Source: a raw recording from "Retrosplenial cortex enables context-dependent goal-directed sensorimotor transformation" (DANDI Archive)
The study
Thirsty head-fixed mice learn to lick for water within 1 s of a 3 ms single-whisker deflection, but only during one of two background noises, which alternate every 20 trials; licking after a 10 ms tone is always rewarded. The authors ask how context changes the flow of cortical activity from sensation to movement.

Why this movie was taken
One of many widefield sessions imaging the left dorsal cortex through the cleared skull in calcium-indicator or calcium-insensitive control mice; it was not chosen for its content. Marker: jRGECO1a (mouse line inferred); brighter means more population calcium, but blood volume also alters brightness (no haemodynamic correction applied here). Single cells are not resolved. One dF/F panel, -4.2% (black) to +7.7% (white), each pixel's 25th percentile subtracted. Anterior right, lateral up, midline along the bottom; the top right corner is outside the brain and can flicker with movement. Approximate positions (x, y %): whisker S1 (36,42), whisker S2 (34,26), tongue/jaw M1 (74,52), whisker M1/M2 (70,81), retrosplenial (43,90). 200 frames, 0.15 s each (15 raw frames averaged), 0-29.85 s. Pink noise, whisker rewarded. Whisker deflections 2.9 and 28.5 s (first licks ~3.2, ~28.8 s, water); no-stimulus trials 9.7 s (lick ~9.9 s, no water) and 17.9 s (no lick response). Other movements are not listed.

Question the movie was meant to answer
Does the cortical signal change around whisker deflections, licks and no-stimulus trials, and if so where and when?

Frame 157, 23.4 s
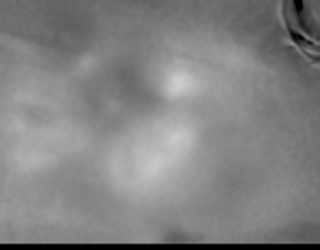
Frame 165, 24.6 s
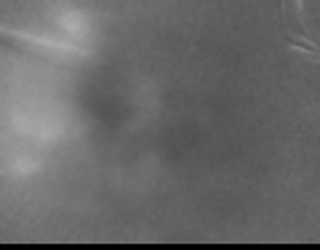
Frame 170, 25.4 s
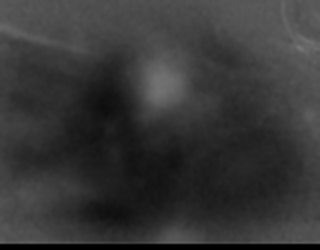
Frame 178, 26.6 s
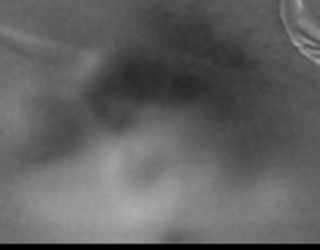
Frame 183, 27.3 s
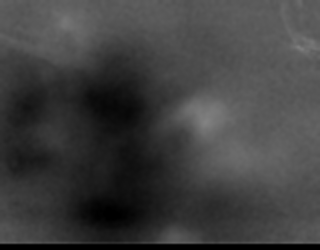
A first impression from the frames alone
Deep silence changes territory: posteromedial and frontal first, then somatosensory and anterolateral, with a one-frame recovery between. Seen: suppression is deepest posteromedially and frontally at 25.5 s. Nearly all cortex returns toward baseline for one frame at about 25.65 s. At 26.4 s the dark zone covers S1/S2 and anterolateral cortex while posteromedial cortex has recovered, and at 26.6 s medial cortex is active with lateral cortex still dark. Inference: the two bouts have partly complementary maps, so this looks like silence being handed between networks rather than one global dip. A drowsy, local-sleep-like episode is possible, yet the mouse responds correctly to the deflection at 28.5 s.

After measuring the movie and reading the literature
Cortex dims twice, in different places
Once in a 30-second clip of one mouse, the calcium signal over much of the cortex falls for over a second, recovers for one frame and falls again, and the dim zone changes shape; this is probably a large patchy slow fluctuation of a kind already known, although its cause could not be tested here.

What could not be tested comes first: there is no blood-volume channel, pupil, whisker video or LFP, and each frame averages 15 raw ones. Cause, arousal and onset order are therefore inferred or unknown.

What is seen is one episode in one clip of one mouse. From 25.05 to 26.4 s the cortex mean falls from a clip median of +0.76% to -2.2%, returns for one 0.15 s frame to -0.44%, then drops to -2.9%, the lowest in the clip. At 25.35-25.5 s posteromedial, limb and frontal cortex are darkest; at 25.95-26.4 s somatosensory and anterolateral cortex are. That much of the first account holds.

The hand-over does not. At 25.8 s, a frame missing from the supplied sheets, both territories are dark together, and 88% of the first dark area darkens again. Leaving out that frame made the two maps look complementary. The medial part then recovers first, and a medial-weighted dip returns at 27.3 s.

Averaging cannot create two places from one, but it hides any order faster than 0.15 s and may blur several brief fluctuations into a one-frame recovery. Subtracting each pixel's 25th percentile sets zero by clip, so low does not mean silent. Clipping hides the deepest values.

I favour patchy neuronal down-fluctuations after a movement-like burst, about 70%. The cortex mean jumps by up to 2.8% in one frame, against 0.77% in the single tdTomato control. Fast medial-lateral switches, within 0.45 s, occur in 3 of 4 other calcium movies and 0 of 1 control. Several results cut the other way. That time limit was chosen afterwards, and at 1 s the control switches too. Local one-frame steps in the control reach 4.53%, against 5.88% here. Equally wide dips occur in other movies. Maps half a second apart often differ, so the change of shape is near the ordinary range. The edge strips move with the cortex, and motion proxies rise slightly at 25.65-25.95 s and at the rebound. Slow blood-volume undershoot may deepen the trough.

Sleep or drowsiness is not shown; the mouse licks about 0.3 s after the next deflection. The source-paper passages I read average trials and do not describe such dips, though most of its Discussion was unread. The nearest work I opened, PMC10015011, already reports patchy, shifting wave patterns in awake mice. What remains is a single calcium example in a task mouse. Session-wide 100 Hz maps with reflectance and pupil would decide it.

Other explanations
(1) Blood-volume undershoot after the burst. For: no correction; in the PB175 clips most burst peaks with enough clip left are followed by minima at about 1.8-3.6 s (printout cut off, so not all movies were read), and this minimum comes 1.8 s after the 161 peak; the control makes map changes over about 1 s. Against: whole-cortex reversals within 0.15 s. Main cause 12%; contributor about 50%.
(2) Movement or focus. For: corner proxy slightly raised at 172-174, vessel and corner change at 178; control has large local steps. Against: both proxies far below lick size through most of the dip; dark shapes follow cortical territories. Main cause 8%.
(3) Lamp or camera drop. For: edge strips move with the cortex. Against: corner steady, bright patches, uneven map. 2%; raw intensity not seen.
(4) The change of map is ordinary decorrelation. For: typical map correlation in this clip is 0.42 at lag 3 and 0.17 at lag 6 (5th percentiles -0.36, -0.59); -0.41 at lag 3 is just outside, 0.00 at lag 6 is ordinary; other troughs reach -0.40 (this clip), -0.51 (rec_16213809), -0.66 (rec_16214044), -0.45 (rec_16214095), -0.44 (rec_16214096) and -0.81 in the control. I chose the pair after seeing it. About 60%; compatible with the main explanation.
(5) Silence actively handed between networks. Against: frame 173 dark in both, 88% re-darkening, variable order. About 4%.

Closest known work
Nearest, opened: PMC10015011 (passages): voltage imaging of awake mice; local wave patterns increase in wakefulness, with transient 'sleepiness' phases inferred from low heartbeat, less facial movement and fewer local waves. Same: patchy, changing mesoscale activity in awake mice. Differs: voltage, wave patterns and not dips, no licking task. Left as new: only one calcium example of a double dip with a change of map in a task mouse.
PMC5401891 (opened): slow-wave motifs ('V to M', 'S to RS') from anaesthesia towards waking; cites slow waves in resting wakefulness. Differs: depolarising events under barbiturate.
PMC4686423 (opened): describes OFF periods and local slow waves in low vigilance and induces them in awake mice through the thalamic reticular nucleus. Differs: electrodes, induced.
PMC6476345 (opened): two LFP components alternate in synchronised states in rats; laminar, no cortical map.
Search results only, not opened: PMC12632314, PMC11116703, PMC9722264.

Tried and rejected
Strict complementarity: rejected (frame 173; 88% re-darkening). Fixed medial-to-lateral order: rejected. The template cross-correlation peaks with medial leading in rec_16213809 (0.35 at +0.9 s) but with lateral leading in rec_16214096 (0.45 at -0.9 to -1.05 s) and is weak in this clip without the episode (0.18); my earlier report named only the first. Repeated frames: none. Uniform light loss: not supported. Movement: not the likely main cause, not excluded at 173-174 and 178. Literature on frequency-dependent cycling of mouse networks was searched and not found. Not testable: raw-rate onset maps, pupil, whisking, reflectance, whole-session search.

